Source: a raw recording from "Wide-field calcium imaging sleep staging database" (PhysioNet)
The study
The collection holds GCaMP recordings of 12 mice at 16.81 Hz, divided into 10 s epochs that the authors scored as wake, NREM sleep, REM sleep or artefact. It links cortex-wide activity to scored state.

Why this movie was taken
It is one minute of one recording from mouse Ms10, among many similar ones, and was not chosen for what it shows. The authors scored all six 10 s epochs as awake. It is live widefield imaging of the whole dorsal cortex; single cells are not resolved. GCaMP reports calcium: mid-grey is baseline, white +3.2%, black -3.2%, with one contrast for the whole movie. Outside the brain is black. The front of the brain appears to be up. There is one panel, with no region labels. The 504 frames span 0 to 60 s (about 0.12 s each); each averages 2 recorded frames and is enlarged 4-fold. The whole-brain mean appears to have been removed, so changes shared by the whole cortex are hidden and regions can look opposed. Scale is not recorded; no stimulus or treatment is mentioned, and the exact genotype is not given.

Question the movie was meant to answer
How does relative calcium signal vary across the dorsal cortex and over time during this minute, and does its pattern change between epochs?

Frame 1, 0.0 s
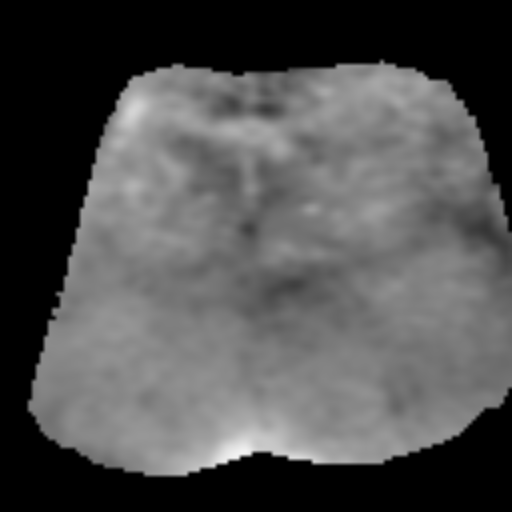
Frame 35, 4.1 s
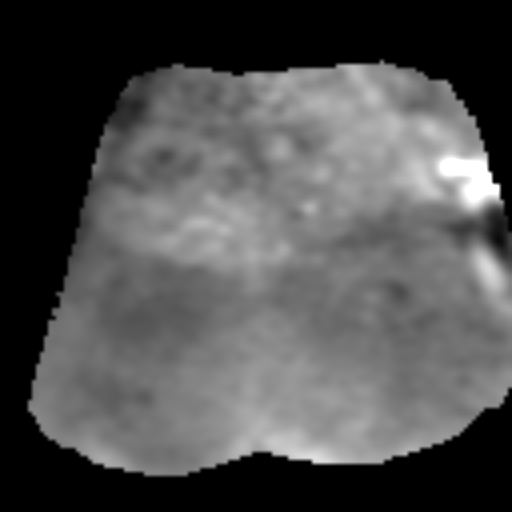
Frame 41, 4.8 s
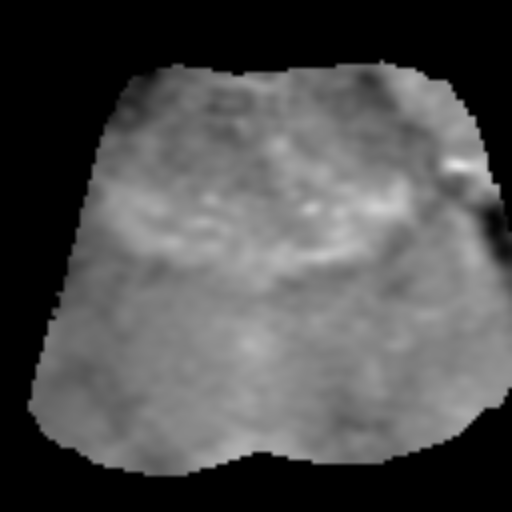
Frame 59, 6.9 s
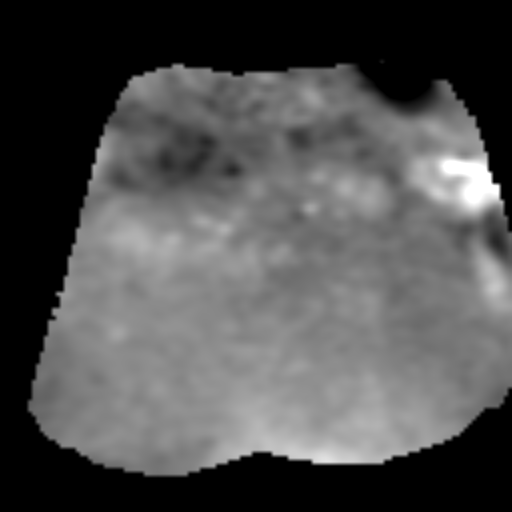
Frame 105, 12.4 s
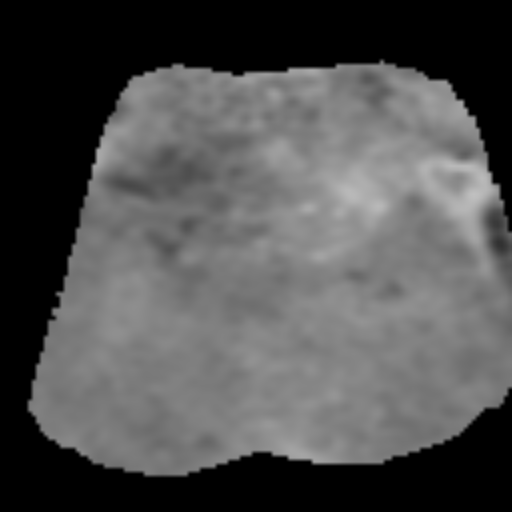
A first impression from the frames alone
A fixed hook-and-loop structure at the margin largely disappears near 20-22 s, when the average cortical map changes. Seen: a bright streak above a loop recurs in the same place from 1.7 s to about 20.5 s, shrinking and growing without moving much. By 22.2 s it is essentially gone; later margin highs are smooth (33.9, 53.0 s) or oblique (49.4, 51.8 s), with only small remnants at 25.6 and 59.9 s. The notes place the lasting change in band strength and in posterior midline sign between about 17.5 and 24 s. Inference: a stable hook could be the residual of a fixed structure displaced from its position in the baseline image, so a lasting head or brain shift may have changed the average map without a change in arousal. A posture change could also have changed cortex and tissue position together.

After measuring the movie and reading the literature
Edge artefact fades before a slower cortex change
A bright hook at the right edge of this awake mouse's imaging window fades at about 18 s while the cortical map drifts to a new average over the next several seconds; the hook looks like a movement-type artefact of this one mouse, and whether it and the map change share a cause could not be settled.

What could not be tested comes first: there are no raw frames to register, no reflectance channel, no EMG and no video. The cause of both changes is therefore untested.

What is seen is one event in one movie. A hook and loop at the right edge of an awake mouse's cortex keeps nearly the same shape and place from 6 to 17.5 s, apart from a dip near 12-13 s. It is lost at 18.0 s within about 1.5 s, just before a jerk at 18.8 s and earlier than the first reader placed it. It does not simply vanish: at 45-49 s the pattern is inverted, and a weak streak returns near the end.

The hook belongs to this animal. It is clear in 2 of 4 Ms10 movies, partial in the other 2, and absent in 2 of 2 other mice, whose windows differ in outline. A sharp, saturating, sign-reversing feature at the window's edge is best read as moving or refracting tissue, not neural activity; which tissue is inferred.

The map change is real too. Most of it is a ramp over roughly 2.4-6.6 s around 19-22 s in 14 of 15 fits, with about 40% complete just after the hook loss; a substituted abrupt step was recovered as abrupt. Fine-texture modes also lack the signature of simulated translation. A sudden rigid shift is unlikely to explain the whole map, but slow creep, tilt or defocus could.

Are they linked? With the map axis fixed from this movie, fine texture follows the hook in 2 of 3 other Ms10 movies, the broad map in only 1 of 3. In fc6 the relation exceeds every time shift and 5 of 5 bout steps go the predicted way; but fc9 is not significant, fc11's broad map goes the wrong way, and in fc6 12% of hook-free axes do as well for fine texture. Fc9's abrupt cortical switch had no hook before it, and hook switches do not bring unusually large cortical steps in fc1 or fc6. A shared behavioural or mechanical cause is kept at about 40%; coincidence is close behind.

Processing could contribute: mean removal can spread the edge signal over the cortex, though it appears too small to be the whole story in fc1, and averaging or clipping distorts amplitude, not timing on this scale.

The record says nothing of this and its paper was not found. The nearest paper opened describes movement and blood artefacts of this general kind. The practical lesson is to mask this margin in Ms10 and not to read the two average maps as different awake brain states.

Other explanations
A. Lasting rigid head/brain shift as the whole cause (first reader): about 15%. The decisive test, raw registration, cannot be run. For: fine texture changes with the map, the fine-texture link recurs in 2 of 3 movies, a jerk at 18.8 s, about 40% of the change done by 19.1 s. Against: most of the map change is a resolved ramp. The two leading fine modes do not look like x/y derivatives of one image: smallest singular value 0.915 in fc1 (0.72-0.82 in other Ms10 movies, a little below the unrelated-texture range) against 0.13-0.24 for simulated translation and 0.86 or more for unrelated textures (mixed modes weaken this). Slow creep, tilt or defocus are not excluded.

B. Coincidence of an edge artefact with slow drift or ordinary awake fluctuation: about 35%. For: a single event, strongly autocorrelated data, fc9 null, fc11 broad opposite, modest specificity. Against: fc6, 5 of 5 bout steps.

C. Processing: leak through whole-brain mean removal, about 8%. The margin can move the global mean by 0.21% against a cortical step of 0.43% rms; the link survives margin mean as covariate (-0.82/-0.79) and margin mean hardly follows hook in fc1 (r 0.16), but in fc11 the two are mixed (r 0.53). Temporal filtering by the authors is unknown.

D. Residual haemodynamics after a change in behaviour: a mechanism within the best explanation; no reflectance channel, untested.

E. Arousal change: all six epochs scored awake; finer arousal untestable here.

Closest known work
Nearest opened: PMC12119086 (passages read). GFP controls in mouse cortex show large, spatially varied blood signals; the authors name locomotion onset, chewing and licking (masseter) as the strongest drivers of brain movement. Same: movement and vessel artefacts in mouse cortex. Differs: mostly two-photon; no persistent edge shape or delayed map change.
PMC5648115 (passages read; not shown to be this database's paper): awake GCaMP widefield, reflectance correction, global signal regression said to remove motion among other global sources; nothing tracked motion in the pouch. Differs: no margin hook in the passages read.
PMC6953699 (passages read): human fNIRS; jaw/temporalis movement gives abrupt oscillations and slower baseline changes. Same: local muscle with fast and slow optical parts. Differs: species, scalp optodes.
PMC7758068 (passages read): fidgeting drives much neural and blood signal in awake mice. Differs: no margin artefact.
PMC9518861 (search abstract only, not opened): two-channel motion correction.
Left as new: only this mouse's particular hook and its possible, unproven link to a slow map change; no new kind of phenomenon.

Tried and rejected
Raw registration: impossible, only relative signal is given. Matching the map change to fast-jerk maps: core correlations -0.26 to 0.30, no clear match. Fc1 step versus fc9 step: r -0.38; five fine modes from other Ms10 movies capture 0.41 of the fc1 step against 0.06 (maximum 0.17) for shifted copies, so the texture is anatomically fixed, but this does not tell displacement from vessels. My first reading that hook and map are dissociable, from toggle-locked steps, was withdrawn after the fixed-axis test in fc6. My earlier statement that fc11 was simply inconsistent is now split: fine agrees, broad opposes. Texture spectrum after 20 s: spread over 0.05-0.26 Hz, no single rhythm. Lag search gave the map ahead by 1.9 s (fine) or 0.5 s (broad), opposite to the sigmoid delay, so 'hook leads' holds only for the 18-20 s transition.

